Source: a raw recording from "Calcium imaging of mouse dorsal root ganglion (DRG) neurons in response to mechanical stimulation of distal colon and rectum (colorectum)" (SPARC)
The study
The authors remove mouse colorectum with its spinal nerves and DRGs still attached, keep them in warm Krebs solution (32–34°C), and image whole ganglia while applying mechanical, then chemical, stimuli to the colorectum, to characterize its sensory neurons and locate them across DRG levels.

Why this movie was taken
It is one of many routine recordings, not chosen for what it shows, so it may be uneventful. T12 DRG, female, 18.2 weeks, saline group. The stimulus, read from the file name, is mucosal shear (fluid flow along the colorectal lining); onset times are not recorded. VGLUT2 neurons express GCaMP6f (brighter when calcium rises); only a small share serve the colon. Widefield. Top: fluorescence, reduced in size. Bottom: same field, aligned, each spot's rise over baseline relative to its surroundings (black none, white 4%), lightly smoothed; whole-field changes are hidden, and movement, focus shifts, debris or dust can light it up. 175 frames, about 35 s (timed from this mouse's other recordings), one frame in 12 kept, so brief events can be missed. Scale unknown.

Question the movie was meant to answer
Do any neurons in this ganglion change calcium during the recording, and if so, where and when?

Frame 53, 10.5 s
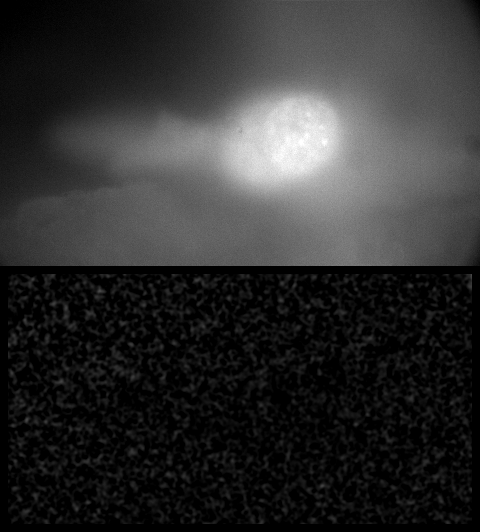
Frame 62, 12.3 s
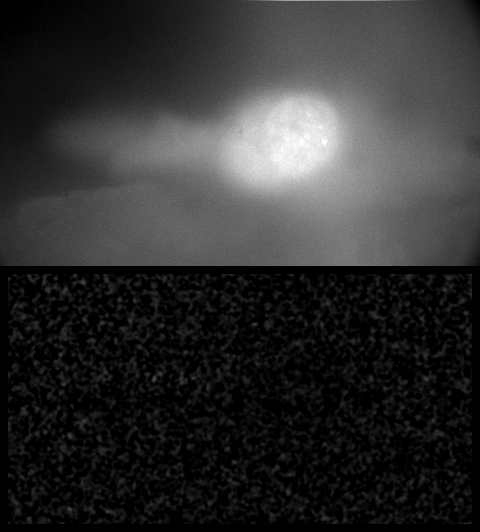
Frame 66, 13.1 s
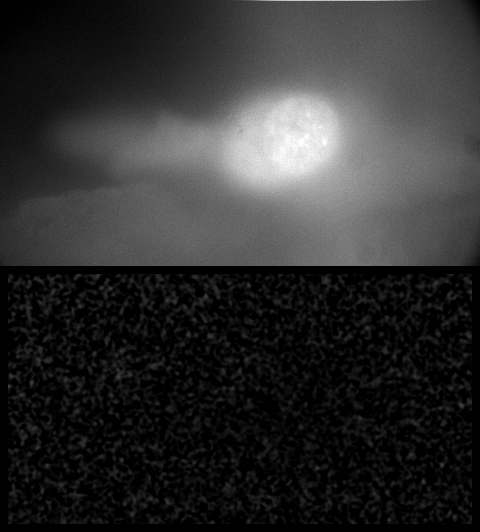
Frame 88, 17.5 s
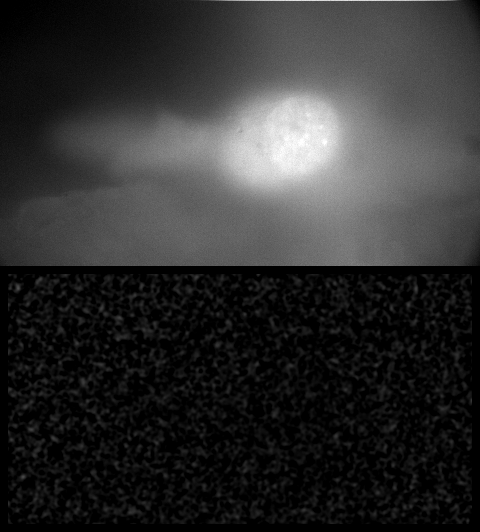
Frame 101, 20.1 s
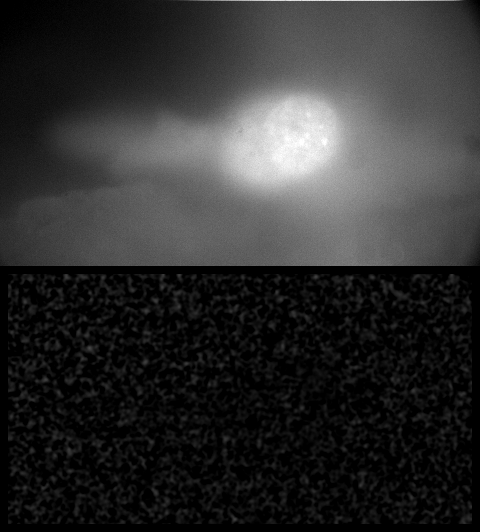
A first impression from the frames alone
One neuron shows a brief calcium rise lasting about 1.5 s while the rest of the ganglion stays at baseline. Seen: a compact spot, absent at 13.9 s, appears at 14.1 s, reaches about 1.8% over its surroundings at 14.7 to 14.9 s and is gone by about 15.7 s. It stays in place while the other bright somata keep their contrast, and it is the largest local rise within the ganglion. Known: in other neurons a single spike gives a faster GCaMP6f rise and decay, and colonic mucosal afferents answer light stroking with brief bursts (PMC6288476). Inference: the climb over about 0.6 s suggests several spikes rather than one, although the light smoothing of the map may stretch it. A partly blurred or deeper soma would look this weak even if its true calcium change were larger. The cause could be shear, spontaneous firing or input from another tissue.

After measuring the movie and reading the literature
One sensory neuron lights up twice, cause unknown
In one recording of a mouse sensory ganglion still attached to the bowel, a single nerve cell brightened briefly at about 14 s and again, more weakly, at about 17 s, probably because it fired a few impulses, but whether fluid flow in the bowel caused this could not be tested.

What could not be tested comes first. There are no valve times, no repeat shear trial at this focus, no colon label and no electrode, so neither the cause nor the number of spikes is shown.

What is seen is one soma, two events, one movie. The first reader's spot sits on a soma visible at rest, at the upper edge of the focused part of the ganglion. In the unsmoothed fluorescence it rises from 0.3% to 1.6% in one frame at 14.1 s, sags, reaches 2.0% at 14.7 s and is back by 15.7 s. None of 300 control discs matched it (1.34% against at most 0.35%). The same soma brightens again, more weakly, at 17.1-18.2 s, which the first reader missed; the footprints correlate at 0.68, against at most 0.33 in 21 other windows. None of 61 other sites showed two such steps.

The smoothing and alignment of the map did not create this: it survives without either, and with four disc sizes. Keeping one frame in 12 may have changed its shape and hidden spikes.

Some measurements go the other way. The second event alone is not exceptional: one control site somewhere in the movie had a step as large. Focus sharpness rose about 1% at the first event even with the soma masked, and a patch 20 px away dipped by 0.2%. The soma was silent in all three other recordings of this ganglion, though only one is in focus. The amplitude is below the 3% the group usually finds per spike. Debris drifts in this movie, but the dark speck over the ganglion stayed at least 42 px away.

My reading is a few action potentials in one neuron. The group reports single-spike transients of 1.31 s and shear-evoked spikes below 2 Hz, and has matched such transients to electrode spikes. I put real calcium transients at 93%.

Shear as the cause I put at 40%. The ganglion shifts at 5-7 s and at 27 s, perhaps marking flow, and both events fall between. But that window is about 60% of the movie, the first event is late in it, and the two spots traced in the other T12 shear movie were active at a different time. Silence in the in-focus distension movie, where injected copies would have been found, fits a mucosal afferent and equally a rarely firing neuron of any target.

The nearest paper opened, PMC7991386, describes this kind of event in this preparation. What is left is one more example in an older female, of uncertain cause.

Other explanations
1. Spontaneous firing or input from another tissue, as the cause of the spikes: about 53%, slightly favoured. For: 2 events, no timing log, and few T12 neurons serve the colon. Against: silent in 1 of 1 in-focus distension movie, where injected copies of events 1 and 2 were recovered in 100% and 98% of placements; but a rarely firing neuron would often be silent for 30 s.
2. Drifting debris, about 4%. For: bright specks drift at the left in frames 21-30 and a dark speck crosses the ganglion. Against: the dark speck never came nearer than 42.7 px in frames 66-95; the spot is bright, stationary, on a soma, and recurs in place.
3. Motion or focus, about 2%. For: the 1.1% sharpness rise with the soma masked, and the small dip at (270,106). Against: shift at most 0.06 px, 0 of 300 controls respond, larger real shifts leave the spot dark, and sharpness does not rise at event 2 (-0.07%).
4. Noise: event 1 below 1%; event 2 alone about 5%.

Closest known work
Nearest: PMC7991386 (opened). Same: preparation, reporter, stimulus, ganglion range, sparse shear-evoked single-spike transients. Differs: larger transients (detection at 3%), other mice. Left as new: only one more example, in an older female, with unproven cause.
PMC6513768 (opened): same group, L5-S1; transients matched to action potentials by simultaneous electrode, usually >3%, back to baseline in 1-2 s; few spikes per stimulus.
PMC6288476 (opened, passages): review; mucosal afferents silent at rest, brief bursts to light stroking.
PMC11017743 (opened, passages): spontaneous DRG transients in vivo, raised by inflammation; GCaMP6s, L4. Supports the spontaneous rival.

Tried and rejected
Data handling as a cause: the map's smoothing cannot have made the events, since they are in the unsmoothed panel; nor can alignment, since they are there without registration. The panel is a spatially reduced 8-bit copy, which may blur and weaken them. Keeping 1 frame in 12 cannot create an 8-frame rise but can alias its shape, hide spikes and make onset look instant within 0.2 s.
Looked for a blurred counterpart in Lyr1_3, as the rig can record two planes at once: none (correlation -0.11 to 0.06, within controls). Motion matches, but the dark speck is not seen there, so simultaneity is unproven; if simultaneous, this absence counts mildly against, though the soma would be out of focus.
A 0.9% blip in Lyr2_2 at frame 152 was set aside: a dark speck crosses the soma at frames 156-163. Negative peaks along the dark speck's path were not read as inhibition.

